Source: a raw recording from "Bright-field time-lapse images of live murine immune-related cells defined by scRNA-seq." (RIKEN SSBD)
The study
The depositors filmed single live mouse cells, then isolated each with an automated cell picker and profiled it by single-cell RNA sequencing, which gave its type. One set covers three cell lines (T cell, leukemia, hematopoietic progenitor), the other primary blood cells (CD4+ T, CD8+ T and B cells).

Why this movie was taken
It is one of many recordings in a collection pairing label-free movies with sequencing-defined cell types, and was not chosen for any event. This cell was typed as the hematopoietic progenitor line; the three lines were apparently imaged as a mixture (inferred from the file name). Greyscale bright field, Nikon Ti2-E, 20x objective, one focal plane; brightness is optical contrast and depends on focus, not a reporter. 30 frames, 1 min apart, 0 to 29 min. The field is a 32 x 32 µm crop, enlarged 4x to 0.08 µm per pixel, with fixed contrast and no averaging. The crop appears to be re-centred on the cell in each frame (inferred), so travel cannot be read. No treatment or stimulus is recorded; medium, temperature and substrate are unknown.

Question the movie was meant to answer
What do the outline, size and internal texture of a live cell of this type look like, and do they change over 29 min?

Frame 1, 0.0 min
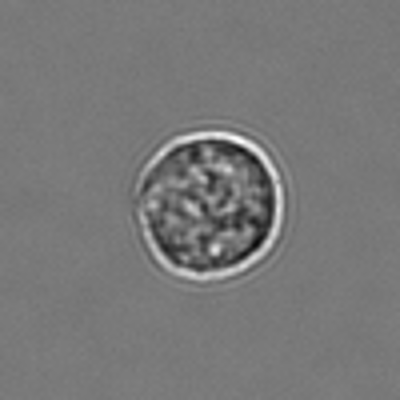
This is a single mouse hematopoietic progenitor-line cell, a suspension cell that normally grows and divides without anchoring firmly to a surface. In such cells, an actomyosin cortex under the plasma membrane holds the cell round by balancing tension against internal pressure. Inside, a large nucleus usually leaves a limited rim of cytoplasm holding mitochondria, vesicles and some lipid droplets, which motors and ATP-dependent stirring keep moving. The recording asks how steady this outline, size and texture remain over 29 min with no known stimulus, in a cell whose type was assigned afterwards from its transcriptome.

At the start the cell is rounded and appears intact, about 11.5 µm across, with a sharp, nearly continuous boundary and no blebs, uropod or spread lamella. The cortex therefore seems to be under fairly even tension. One flank is the exception: there the edge is faint and slightly notched, which could be a small local fold or protrusion, or membrane lying out of the focal plane. The interior is densely granular, as expected for organelle-rich cytoplasm above and below the nucleus, and no nuclear border or aligned chromosomes can be made out. One compact, highly refractile spot near the periphery is probably a lipid droplet or vesicle. A single frame cannot establish viability or cell-cycle stage.

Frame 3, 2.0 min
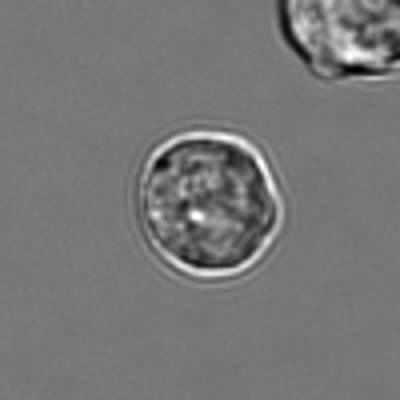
The cell is probably being carried across the dish while its outline becomes uneven. Against the faint fixed background of the field it moves about 30 µm in the first minute and 26 µm in the second, in nearly the same direction. Travel this fast and straight, with no lasting front, looks more like passive drift in the medium than crawling.

Its overall width stays near 11.5 µm, so it changes shape with no clear change in size. By 1 min the first faint flank has become a smooth edge, while the opposite side is flattened and faint. By 2 min that side carries a low, blunt bulge with a continuous border. Cortical tension or membrane-cortex attachment may have weakened locally so that internal pressure pushed the surface out, as in a shallow bleb; a small actin-driven protrusion is also possible.

The granules are rearranged so completely each minute that individual organelles, including the refractile spot, cannot be followed. If the cell rolls as it drifts, each step is most of its roughly 36 µm circumference, so turning alone could do this and could also carry one irregular patch from flank to flank. Active stirring may add to it.

A neighbour that looks larger, with a small bleb-like bump, comes into the field at 2 min. Its position fits a cell that stayed put while this one drifted past. They do not touch.

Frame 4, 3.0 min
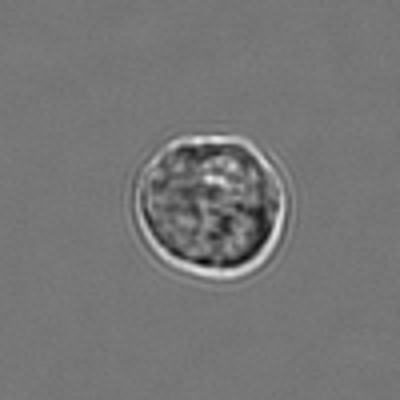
The cell's surface keeps changing within a minute, so the single blunt bulge of 2 min was not a stable front. The cortex now holds one side nearly flat between two shoulders, while the flank that bulged has broadened into a shallow outward curve. There a thin, paler strip separates the membrane from the darker cytoplasm, and the opposite flank shows a fainter double edge. Such organelle-poor margins would fit shallow blebs, where membrane has lifted from the cortex and mostly fluid has entered; low ruffles or tilted membrane seen in one focal plane are alternatives. The cell is about 12 by 11.3 µm, slightly wider across these flanks, which points to a change of shape rather than clear growth.

The granules are again completely rearranged, and the compact refractile spot is not identifiable. The neighbour has left the field, a relative shift of at least about 6 µm, as expected if this cell is still drifting past a neighbour that stays put. Rolling therefore remains a likely contributor, and part of the new outline may be another face of the same cell rather than fresh remodelling.

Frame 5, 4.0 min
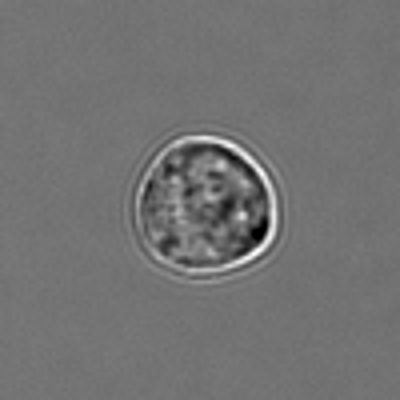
The cell has pulled its outline back into a more compact form, so the broad margins of 3 min lasted no more than about a minute. Its width falls from about 12 to 11.2 µm while the other axis stays near 11 µm. The flat side is now curved, the pale strip beneath the bulging flank is gone, and the border is continuous. This would fit shallow blebs retracting: in other cells, actin reassembles under the lifted membrane and myosin draws it in within a minute or two. Rolling could also turn those margins out of view, and the smaller profile need not mean lost volume, since depth is unseen.

Tension is still probably uneven, because the cortex now bends most tightly at one blunt corner. A dark patch beneath it could be dense cytoplasm or a local focus effect. The granules are again rearranged; a compact bright spot near this corner may be a droplet or vesicle, but cannot be matched to the earlier one.

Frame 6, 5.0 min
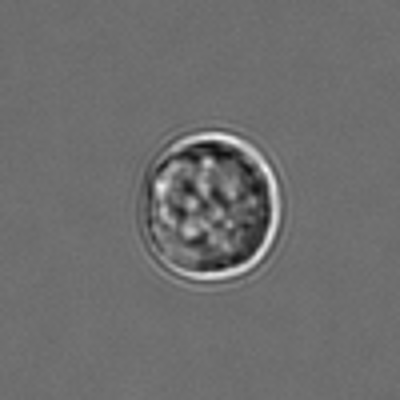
The cell has relaxed the blunt corner of 4 min into an even curve, so that tight bend was also short-lived. It has narrowed across its flanks to about 10.7 µm and lengthened to about 11.7 µm along the other axis, leaving its projected area nearly the same. That fits cytoplasm being redistributed as cortical tension shifts, without clear swelling or shrinkage, although depth remains unseen.

The flank opposite the former corner is now flattened, and its bright border has faded. The cortex may be locally tighter there, or the membrane may slope out of focus. Similar faint, flat stretches appeared on different sides in the first minutes, so one irregular patch carried around by rolling is as plausible as repeated local remodelling.

The dark patch vanished with the corner, which favours a curvature or focus effect over a lasting organelle cluster. The granules look coarser and again cannot be matched, so organelle movement cannot be separated from rotation.

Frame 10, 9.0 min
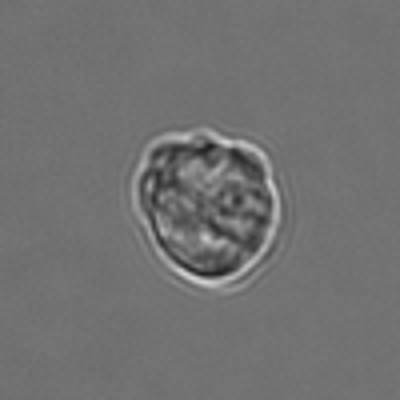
The cell has gone from shallow, one-sided shape changes to several protrusions at once, so its outline is now uneven across about half the perimeter. It is still being carried along: from 5 to 6 min it moves about 25 µm against the field's background, in much the same direction as in the first two minutes. From 6 to 7 min the outline was only flattened or bluntly angled in places. At 8 min one flank dented inward beside a rounded shoulder, and within the next minute a small knob about 1.5 µm wide and broader lobes appeared on one half, with notches between them. The opposite half stays smooth and tapers.

On one lobed flank, a dark inner contour continues the line of the cell body beneath the outer membrane. That would fit a bleb lifted off the cortex, though a ruffle or overlapping fold could look similar, and the whole cell has lost contrast at 9 min, so it probably lies farther from the focal plane. Rolling may have brought some lobes into view, but a single irregular patch no longer explains so many. The smooth-versus-lobed asymmetry could be early polarization; one frame cannot show that it lasts.

The cell now spans about 12.7 by 11.7 µm, with no sign of shrinkage, so blebbing alone does not indicate apoptosis.

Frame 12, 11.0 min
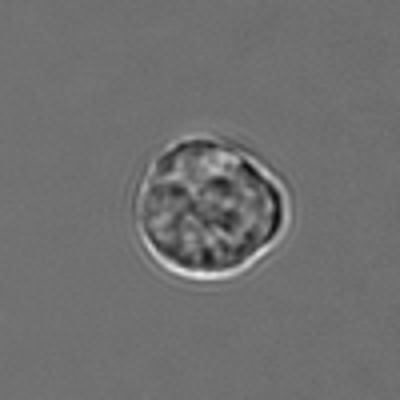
The cell has lost the several small lobes of 9 min and now carries one broad, blunt bulge, so its outline is yielding in a different place. By 10 min the knob and notches were gone, leaving an angular outline with a second contour up to about 1 µm inside the edge on several flanks. From 9 to 11 min the whole cell is low in contrast, rim and granules alike, so it probably sits above or below the focal plane. Membrane sloping through that plane is therefore at least as likely a cause of the doubled edge as shallow blebs or folds flattening around the cell body. By 11 min most of the outline is evenly curved, and the bulge rises beside a shallow concavity, probably where pressure pushes past a less tense stretch of cortex. The dark crescent beneath it could be dense cytoplasm or refraction at a steep edge.

The smooth-versus-lobed asymmetry did not last, which weakens the case for early polarization. A coarse oblique band in the interior may carry over from 9 to 10 min, but the granules are otherwise unmatched, so turning remains possible. The cell still spans roughly 12 µm, so its shape changes without evident swelling or shrinkage.

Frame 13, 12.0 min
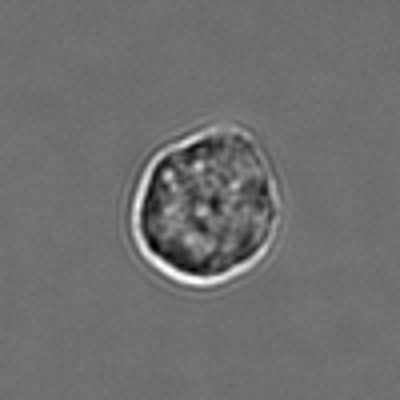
The cell has flattened the blunt bulge of 11 min and now pushes out a broad shoulder roughly a quarter turn around its outline, again beside a shallow concavity. Either cortical tension fell at a new site as the first was pulled in, or the cell turned and carried the same bulge round. The dark crescent did not travel with the bulge, and the granules do not match after a simple turn in the image plane, so a pure in-plane rotation is unlikely; tumbling combined with remodelling is not excluded.

The flank beside the shoulder is flattened, with a thin, faint border and a tiny notch, perhaps a fold where the membrane slopes out of focus. The cell is now about 13 by 11.8 µm, longer by roughly 1 µm toward the shoulder, and its projected area is about 7% larger. A slightly flatter cell, or the sharper rim as it returns toward focus, would explain that without growth.

Several compact refractile granules, probably droplets or vesicles, now stand out against finer texture. Because rim contrast also recovers, they more likely came into focus or turned into view than newly formed.

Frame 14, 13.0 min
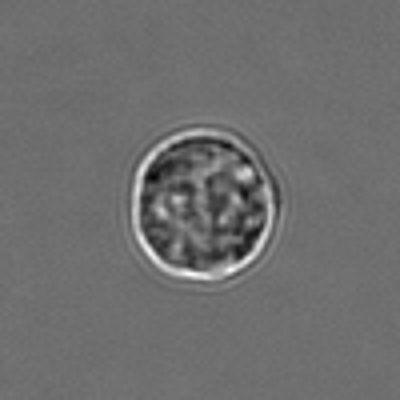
The cell has drawn its shoulder in and become almost evenly round, so the uneven cortical state of 12 min lasted no more than about a minute. The concavity and tiny notch are gone, and a nearly continuous border now surrounds the cell. Cortical tension is probably more uniform, as when actomyosin recovers beneath a protruding region, although tumbling could also have turned the shoulder out of profile.

The cell shrinks from about 13 by 11.8 µm to 12.2 by 11.4 µm. Its projected area is about 7% smaller, but a flatter cell rounding up in depth would do this without losing volume.

Rounding is not complete: on the flank that was flattened, a thin dark cap lies just outside the bright border, perhaps a shallow bleb or fold, or membrane sloping out of focus. The granules look coarser and are again unmatched; one bright spot about 1 µm wide near this flank may be a droplet or vesicle. The return to a smooth outline argues against progressive blebbing so far.

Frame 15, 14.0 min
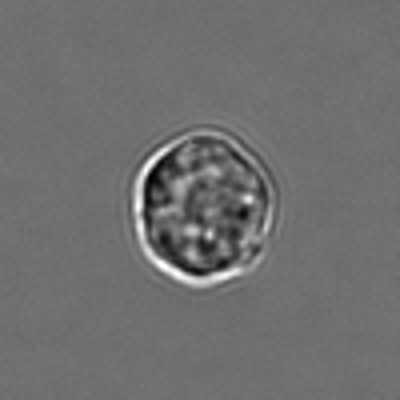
The cell is slowing as its outline becomes uneven again: it moves about 13 µm against the field's background in this minute, about half its earlier measured rate and in the same direction, so it is probably losing its drift or catching on the surface. It holds its rounded form for only about a minute. The outline is now angular, with flattened stretches between blunt corners, and a small lobe about 2 µm wide rises from one flank beside a shallow concavity. The border is faint and interrupted where the lobe joins the body. Cortical tension or membrane attachment probably weakened there, but the speckled texture inside fits a clear, fluid-filled bleb poorly. A bleb that cytoplasm has already entered, or a small ruffle or fold, is more likely.

The dark cap of 13 min has gone from its former site. Rolling over 13 µm would turn the cell by about a third, which could hide the cap or bring the lobe into profile. The bright spots do not match under one simple in-plane rotation, so tumbling and remodelling remain entangled.

The cell is now about 12.6 by 11.2 µm, longer and narrower with nearly unchanged projected area, which again suggests redistribution of cytoplasm. A finer-textured central patch with a curved dark margin might be part of the nucleus, though one focal plane cannot establish this.

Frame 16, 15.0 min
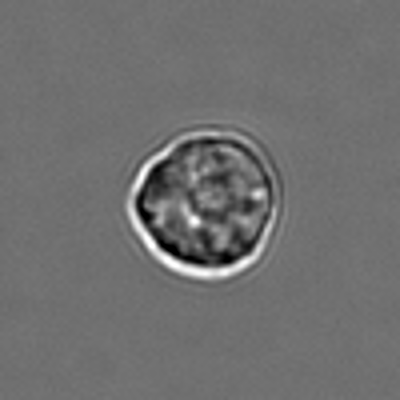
The cell has nearly come to rest, moving only about 3 µm in this minute, and its surface can now be judged without much rolling. It has drawn in the small lobe of 14 min, leaving only a blunt corner with a continuous border. Meanwhile, its roughly opposite flank has gained a shallow notch beside a broad, angular shoulder. For the first time, internal features clearly persist: a bright granule near one flank, another deeper inside, and the central patch, each displaced by about 1 µm or less. A large tumble is therefore unlikely over this minute, and the lobe's loss looks more like true cortical remodelling, probably actomyosin retracting one site while tension or attachment changes at another. The return of a traceable interior just as travel stops also suggests that much of the earlier reshuffling was the cell turning.

The cell is now about 12 µm across both ways, shorter and wider with nearly unchanged projected area, so cytoplasm was probably redistributed again.

The central patch is now rounder, about 2 µm wide inside a dark rim. It is too small to be the whole nucleus of such a cell; a nucleolus or a clearing among organelles is possible.

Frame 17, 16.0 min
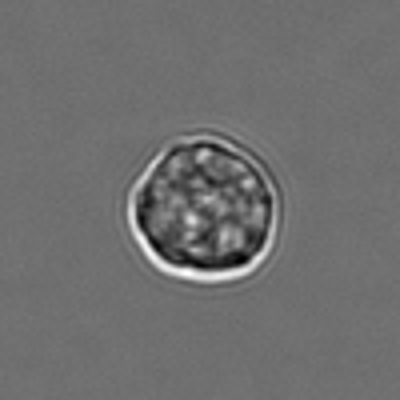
The cell keeps its size, about 12 µm across both ways, and stays nearly in place, moving less than 2 µm, while its cortex makes only modest local adjustments. The shallow notch of 15 min has opened into a nearly straight flank, and its angular shoulder has softened. A smaller dent now lies farther round the outline, where the border is faint. Cortical tension has probably evened out at the notch, while the new dent could be a slight inward pull, a small fold, or the old notch displaced by a slight turn.

The interior again carries over as well as in the previous minute. The deep bright granule has a likely counterpart within about 0.5 µm, the peripheral one has shifted by about 1 µm and dimmed, and the overall pattern fits with almost no rotation. A large tumble is therefore unlikely, and the opening of the notch is probably real remodelling; stirring or a small tilt can account for the texture that did change.

The round central patch and its dark rim are gone. That favours a passing gap among organelles over a nucleolus, although a nucleolus could have moved out of focus.

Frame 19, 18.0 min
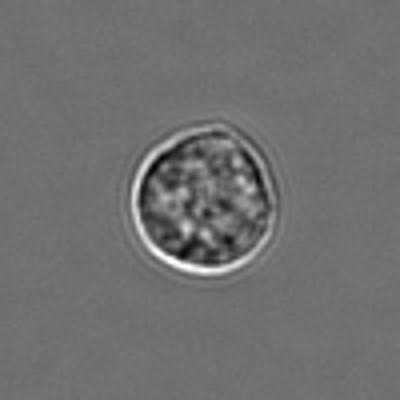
The cell's cortex has gathered its unevenness onto one side, while the opposite half has smoothed into an even curve. At 17 min the straight flank of 16 min dipped slightly inward beside a rounded shoulder, and the border was briefly interrupted at the shoulder's end. By 18 min a blunt, faint-edged corner has risen close to that gap, with flattened flanks on both sides and a small, weakly bordered stretch farther round. Pressure may be pushing cytoplasm out where cortical tension or membrane attachment is weaker; a small actin-driven ruffle or fold is also possible.

Several granules can now be followed: a bright peripheral one through all three frames, and a deeper pair from 17 to 18 min, all shifting by about 0.7 µm or less in that last minute. A large tumble is therefore unlikely, so the corner is probably true local remodelling. The finer texture still changes, as stirring or slight tilt would cause.

The cell is about 11.5 by 12 µm, a slight narrowing that does not establish volume loss.

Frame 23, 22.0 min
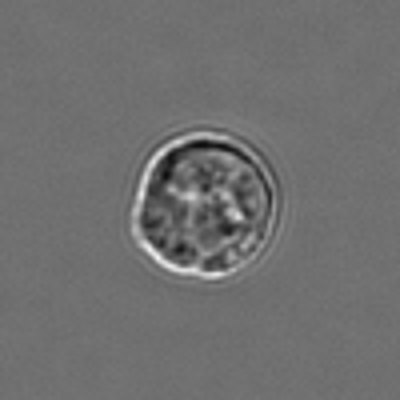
The cell produces its clearest bleb-like protrusion so far and withdraws it within a minute, while its cortex yields at one site after another. At 19 min the corner of 18 min is a blunt lobe beside a concavity. At 20 min that lobe is gone, and a pale, organelle-poor cap about 1.5 µm deep covers another flank, with a dark contour marking the cell body beneath it. Membrane lifted from the cortex by fluid fits this well, though a tilted fold remains possible; its loss within a minute is compatible with blebs elsewhere, which expand in 10 to 30 s and retract over 1 to 2 min (PMC4632591). By 21 min the cap has gone and a low, notched bulge with granular contents has appeared farther round. By 22 min the bulge has flattened to a shallow dent, and a blunt corner marks the former cap's flank.

The cell stays within about 2 µm of its place each minute, so it is no longer being carried along and little rolling is expected. Its granules give only weak support for this: some bright ones stay in the same quadrant, but the pattern as a whole is hardly more alike from minute to minute than between distant times. Local cortical remodelling is the likelier reading, with turning in place not excluded. The cell is about 11.5 by 11.8 µm, showing no lasting elongation or clear size change.

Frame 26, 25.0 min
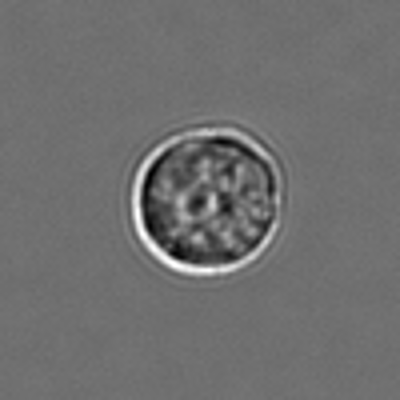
The cell has evened out most of its cortex again, with no new organelle-poor cap visible over these three minutes. At 23 min the dent and corner of 22 min are gone and a blunt apex has risen between two flattened flanks. Much of the interior carries over from 22 to 23 min with little displacement, as clearly as at any time in the movie so far, so the cell barely turned and the dent's loss is probably true cortical recovery. By 24 min the apex has flattened into a broader oval, about 12 by 11 µm, with a faint, doubled edge along one flank. By 25 min the cell is nearly round, about 11.9 µm both ways, with one flattened flank and a weak border beside it. Actomyosin tension has probably become more uniform, although the thicker, brighter rim could also reflect a change in height or focus.

An oblique inner line beside the former notched bulge persists from 22 to 23 min. It may mark the old cell-body edge beneath a refilled bleb, or a nuclear margin or fold. From 23 min on the texture is again hard to match, so tilt remains possible for the later changes. By 25 min a dark spot flanked by bright arcs lies near the centre; a vesicle, a nucleolus or chance overlap of granules could produce it. The repeated recovery of shape and size still argues against progressive blebbing.

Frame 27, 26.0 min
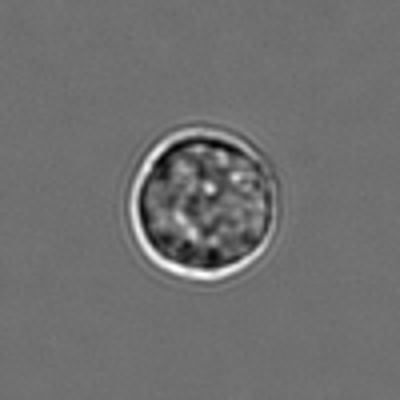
The cell keeps its nearly round form for a second minute, so the more even cortical tension reached at 25 min is holding, with only small local adjustments. It is now about 11.5 by 12 µm, a slight change of proportion without clear swelling or shrinkage. The weakly bordered flank stays in the same place but is fainter over a longer stretch, with a small step where the bright border ends. A shallow lift of membrane or a fold would fit, as would membrane sloping out of focus; no organelle-poor cap is visible there. A blunt corner has also formed about a quarter turn away, beside a flattened stretch.

The central dark spot and its bright arcs are gone, which favours a chance overlap of granules or a vesicle leaving focus over a stable nucleolus. Compact bright granules, probably droplets or vesicles, now stand out near the centre and the weak flank. The persistent weak flank argues against a large in-plane turn, but tilt or organelle stirring could rearrange this texture.

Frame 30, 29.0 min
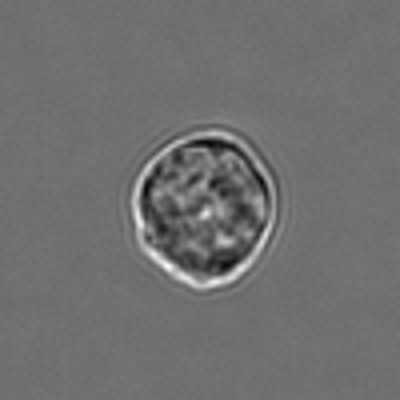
The cell leaves its nearly round state within a minute, so the more even cortical tension of 25 to 26 min was another pause. At 27 min a blunt apex rises beside the weakly bordered flank, where bright granules crowd to the edge and the border almost disappears. By 28 min the outline is angular, with that flank still open-looking, making it the longest-lasting irregularity so far. Granular contents argue against a fluid-only bleb; a cytoplasm-filled bulge, fold or membrane sloping out of focus fits better.

By 29 min this flank has a continuous border again, while a small notch and a blunt corner mark the roughly opposite side. The cell moves only about 1 µm per minute here, and some of its texture may carry over from 27 to 28 min, so it is not rolling along. Actomyosin may have restored one site as another yielded, although the interior is rearranged again by 29 min and turning in place remains possible.

The cell ends at about 11.5 by 12.6 µm, slightly elongated without clear net growth or shrinkage. Over 29 min it repeatedly deforms and recovers, first while drifting and later nearly at rest, with no visible division, lasting polarity or progressive blebbing.

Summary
This hematopoietic progenitor-line cell behaves as a loosely held, rounded cell whose shape is repeatedly disturbed and restored, first while it drifts and then nearly at rest. Against the faint fixed background of the field it moves 25 to 30 µm per minute wherever this could be measured early on (0 to 2 and 5 to 6 min), always in about the same direction. It slows to 13 µm from 13 to 14 min, then stays within about 3 µm per minute. This is probably passive drift followed by settling, not crawling. In such cells, actomyosin tension and membrane-cortex attachment balance internal pressure; where either weakens, the surface can bulge until the cortex recovers. The movie shows the shapes but not these molecules. The cell starts nearly round, about 11.5 to 12 µm across, then forms a shallow bulge at 2 to 3 min and becomes compact by 4 min. Several lobes appear at 9 min and are gone by 10 min; a broad shoulder follows at 12 min, and near-roundness returns at 13 min. A corner rises at 18 min, and a pale, organelle-poor cap, the clearest bleb-like event, appears at 20 min and is gone by 21 min. The cell is nearly round again at 25 to 26 min, then ends angular and notched at 29 min. It does not visibly divide, polarize lastingly or bleb progressively.

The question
The movie answers this partly. The cell is rounded, about 11 to 13 µm across, with a mostly continuous border and densely granular contents (0, 5, 13, 18 and 29 min). Its outline changes within a minute, most clearly at 9, 12, 18, 20 and 29 min, and recovers near-roundness at 13 and 25 to 26 min. Its projected size fluctuates without clear net growth, and volume is unmeasured. Its texture stays granular but loses its detailed pattern in every minute up to 14 min; afterwards the pattern partly persists in some minutes (14 to 16, 17 to 18, 22 to 23 and perhaps 27 to 28 min). Early changes therefore mix turning with real change, and low contrast at 9 to 11 min adds a focus effect. No nuclear border is resolved. Three other cells typed to this line differ: one repeatedly carries a knob, one extends a long rough lobe, one stays rounded to oval. One cell cannot establish what is typical.

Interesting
1. The cell's protrusions mostly disappear within one to two minutes while new ones arise elsewhere, even after it has settled. The lobe lost from 14 to 15 min and the dent lost from 22 to 23 min go while the interior keeps its pattern, so these are probably a cortex that yields and repairs locally; earlier changes could be other faces rolling into view. I am confident of the shape changes, moderately of this cause. Faster three-dimensional imaging of membrane, F-actin and myosin, with and without myosin inhibition, would test it.

2. The pale cap at 20 min excludes granules above a dark contour, whereas the flank at 27 to 28 min contains them. The first may be a fluid-filled bleb, compatible with the 1 to 2 min retraction known elsewhere (PMC4632591), and the second a cytoplasm-filled bulge or fold. Confidence is moderate for the cap and low for the flank; membrane, cortex and cytosol labels would distinguish them.

3. The granule pattern becomes traceable only once the cell stops drifting. A cell rolling 25 to 30 µm per minute would turn most of the way round between frames, so turning probably explains much of the early reshuffling, with stirring or tilt adding to it. Confidence is moderate that the two change together, low for the cause, and the cell's identity cannot be checked through minutes when it moved too far to register. Whole-field imaging every few seconds, with and without gentle confinement and ATP depletion, would separate drift, rolling and stirring.

